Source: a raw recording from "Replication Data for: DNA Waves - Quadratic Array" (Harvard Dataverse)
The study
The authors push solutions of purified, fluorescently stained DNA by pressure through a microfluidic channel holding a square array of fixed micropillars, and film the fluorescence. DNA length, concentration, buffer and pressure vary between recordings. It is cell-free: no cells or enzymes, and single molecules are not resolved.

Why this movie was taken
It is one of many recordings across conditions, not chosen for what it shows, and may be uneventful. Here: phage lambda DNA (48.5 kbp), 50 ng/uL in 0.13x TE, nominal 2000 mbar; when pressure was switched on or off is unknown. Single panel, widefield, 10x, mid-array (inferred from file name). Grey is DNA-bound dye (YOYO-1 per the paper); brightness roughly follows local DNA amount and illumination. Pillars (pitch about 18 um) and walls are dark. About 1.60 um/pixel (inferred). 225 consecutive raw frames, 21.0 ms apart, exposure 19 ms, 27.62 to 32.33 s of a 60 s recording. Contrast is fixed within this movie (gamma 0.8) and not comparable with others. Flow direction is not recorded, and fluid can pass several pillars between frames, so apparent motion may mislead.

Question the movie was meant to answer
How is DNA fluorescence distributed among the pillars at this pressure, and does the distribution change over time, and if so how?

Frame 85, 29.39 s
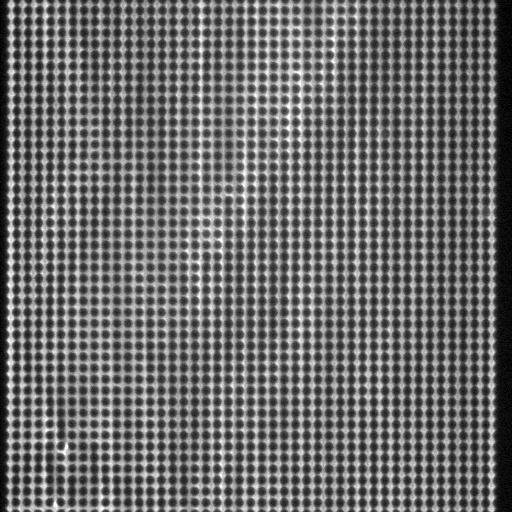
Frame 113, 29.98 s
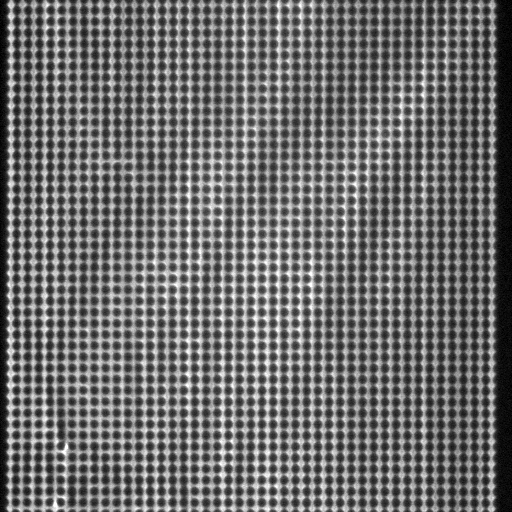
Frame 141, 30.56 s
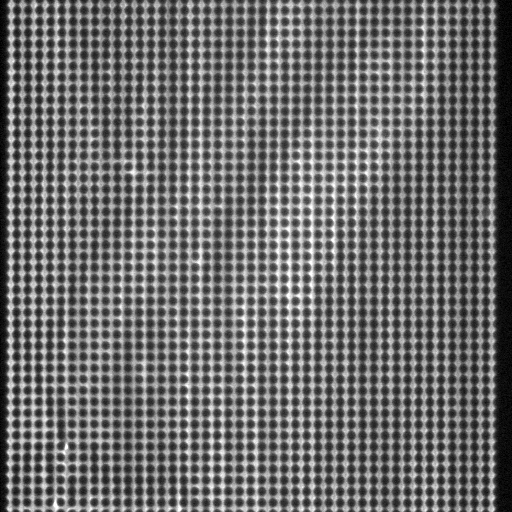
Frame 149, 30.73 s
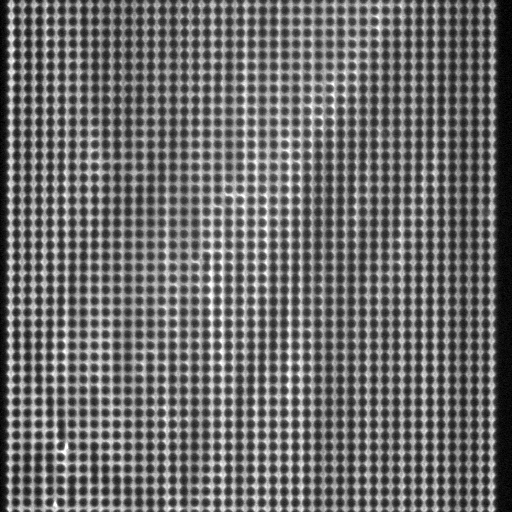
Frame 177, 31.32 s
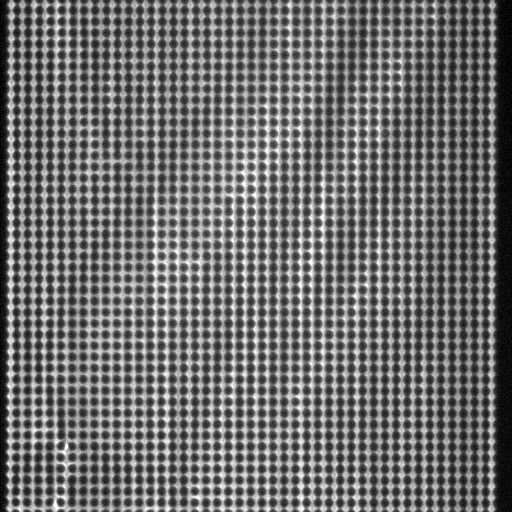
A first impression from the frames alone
The same pillars switch between DNA-filled cross-gaps and DNA confined to lanes as each band passes. Seen: pillars lose their cross-gap signal behind a band (30.37 s), regain it when the next arrives (30.46-30.56 s) and lose it again by about 30.77 s. The notes give a larger relative change in gaps (about 70%) than in lanes (about 25%). Similar sharp rear edges recur at 28.55, 29.39, 29.76, 31.11 and 32.33 s. Known: gaps between pillars in line with the flow are slow zones, and in related arrays vortices there collect and shed DNA. Inference: a band may be a wave of gap loading and unloading rather than a clump of DNA carried past, so each gap could be a two-state store coupled to its neighbours. The rear edge often looks sharper than the front, which would fit abrupt collective shedding.

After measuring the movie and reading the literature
Pillar gaps fill and empty as DNA waves pass
As bright DNA waves cross the pillar array, the sheltered gaps between pillars change in brightness much more than the open lanes, but they move through in-between levels and rise and fall almost mirror-like, with no sign of a clear on/off switch or sudden dumping.

What could not be tested comes first: there is no velocity field, tracer, polarisation or wave-free recording here, so vortices, shedding and coupling between gaps remain inference.

A lambda DNA solution pushed through a square pillar array forms oblique bright bands that sweep past fixed pillars. The first reader noticed that pillars lose the bright bridge to their neighbours behind one band and regain it at the next. This is real. In 16 pillars the gap signal goes 0.29, 0.53, 0.29 at 30.37, 30.56 and 30.77 s, while the lane goes 0.53, 0.67, 0.50 (visible). Over the movie the relative swing is larger in the gap in 1442 of 1443 cells, and the absolute swing in 1305, although the gap is the dimmer place. Two other movies, at 1500 and 3000 mbar, give 1377 and 1323 of 1443. The effect is strongest in the oblique zone but not confined to it.

Gap and lane brighten together, and signal per cell rises by 27-30%. A band therefore carries more signal, but the gap responds out of proportion, so uniformly denser fluid passing by is not enough. Smearing during the 19 ms exposure could flatten the fast lanes. Smearing the gap in the same way over nine cells cuts its excess from 1.75 to 1.27 times, yet the sign holds in 300 of 312 active cells. The size of the disproportion is thus uncertain. Slow zones gaining DNA as the wave arrives and losing it afterwards is the best account, at about 75%; brightness change from DNA stretching was not tested.

The stronger ideas fare poorly. Only 5 of 120 gaps reject a single mode, about chance, while clear two-state controls are rejected 40 of 40; heavily overlapping states would be missed. None of 361 active gaps shows strongly abrupt emptying. Right-hand edges are not sharper on average, and an apparent half-frame lead of gaps over lanes mostly vanished once both were sampled at the same height, leaving at most 0.1-0.2 frame. In favour of two states, the gap histogram is skewed and has a faint shoulder at 3000 mbar.

The phenomenon is in print. The same group reports low-DNA gaps in quadratic arrays with periodic accumulation and shedding of DNA in the vortices there, and ties this to synchronised waves (PMC10893274); a related paper with triangular pillars links waves to DNA accumulating in vortices (PMC10603618). The source paper could not be opened. What is left as new is modest: counts and ratios, and the absence of clear switching or abrupt emptying at this resolution.

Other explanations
1. Passage of proportionally denser fluid. For: the two rise together with near-zero lag. Against: absolute gap swing exceeds lane swing in 1305/1443 cells though the gap is dimmer; 138 cells do not contradict it on this measure. About 5%.

2. Exposure smear in fast lanes: lane DNA passes several pillars in 19 ms, so lane changes could be averaged away. Tested by smearing the gap over 3, 5 and 9 cells: the absolute gap swing still exceeds the lane in 348/349, 333/338 and 300/312 active cells, but its excess shrinks from 1.75x to 1.61, 1.50 and 1.27x. Smear can contribute to the size, not create the sign, at these lengths. As sole cause about 5%.

3. Blur, display or lighting. For: pillar haze follows the gap (r 0.85). Against: largest absolute swing is in the gap; frame mean varies only 107.9-114.1. About 3%.

4. Two-state gap store with abrupt collective shedding. For: skewed histogram, some visually sharp edges. Against: 5/120 gaps non-unimodal, 0/361 strongly skewed falls. About 7%.

5. Brightness change from DNA stretching or orientation. Untested. For: sister paper reports polarisation and extension changing with the waves. Against: large size of gap change (inference). About 5%, and it could contribute.

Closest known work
Nearest: PMC10893274 (opened; Micromachines 2024). Same: lambda DNA in quadratic arrays; dark low-DNA regions form in gaps between pillars in the flow direction, with periodic accumulation and shedding of DNA mass in the two vortices of each gap (its text points to Fig. 8G and Movie S2); gap stagnation zones proposed to precede all other effects, and similar states to synchronise into waves. Differs: 400 ug/mL, high magnification, polarisation; the passages I read give no per-cell gap-to-lane ratio, bimodality or lag test.

PMC10603618 (opened; RSC Adv 2023). Same: waves associated with 'a fairly abrupt accumulation of DNA in the vortices' between pillars; Fig. 4 caption describes intensity over time around one pillar. How pillars synchronise is left open. Differs: triangular pillars.

PMC9611613 (opened): no match for waves or vortices. Kawale et al. on dead-zone washing: known only as cited in these papers, not opened.

Left as new: only the numbers, at 50 ng/uL and 1500-3000 mbar.

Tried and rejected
- Gap leads lane by about half a frame: mostly a half-cell sampling offset; a residual -0.12 (raw) to -0.23 (haze-subtracted) frame remains below what I trust.
- Bimodal gap signal: not found above chance in 120 gaps per movie, low power for overlapping states.
- Slow fill, abrupt drop: not found, with control.
- Sharper right edge: not found on average.
- Active zone as the only place: rejected, weaker elsewhere too.
- Fixed black level and exposure smear as full causes: rejected; smear reduces the size.
- Event averages were selected on steepness, so their peaks are inflated; used only to compare rise with fall.
- A check failed on an indexing error; rerun as a check.

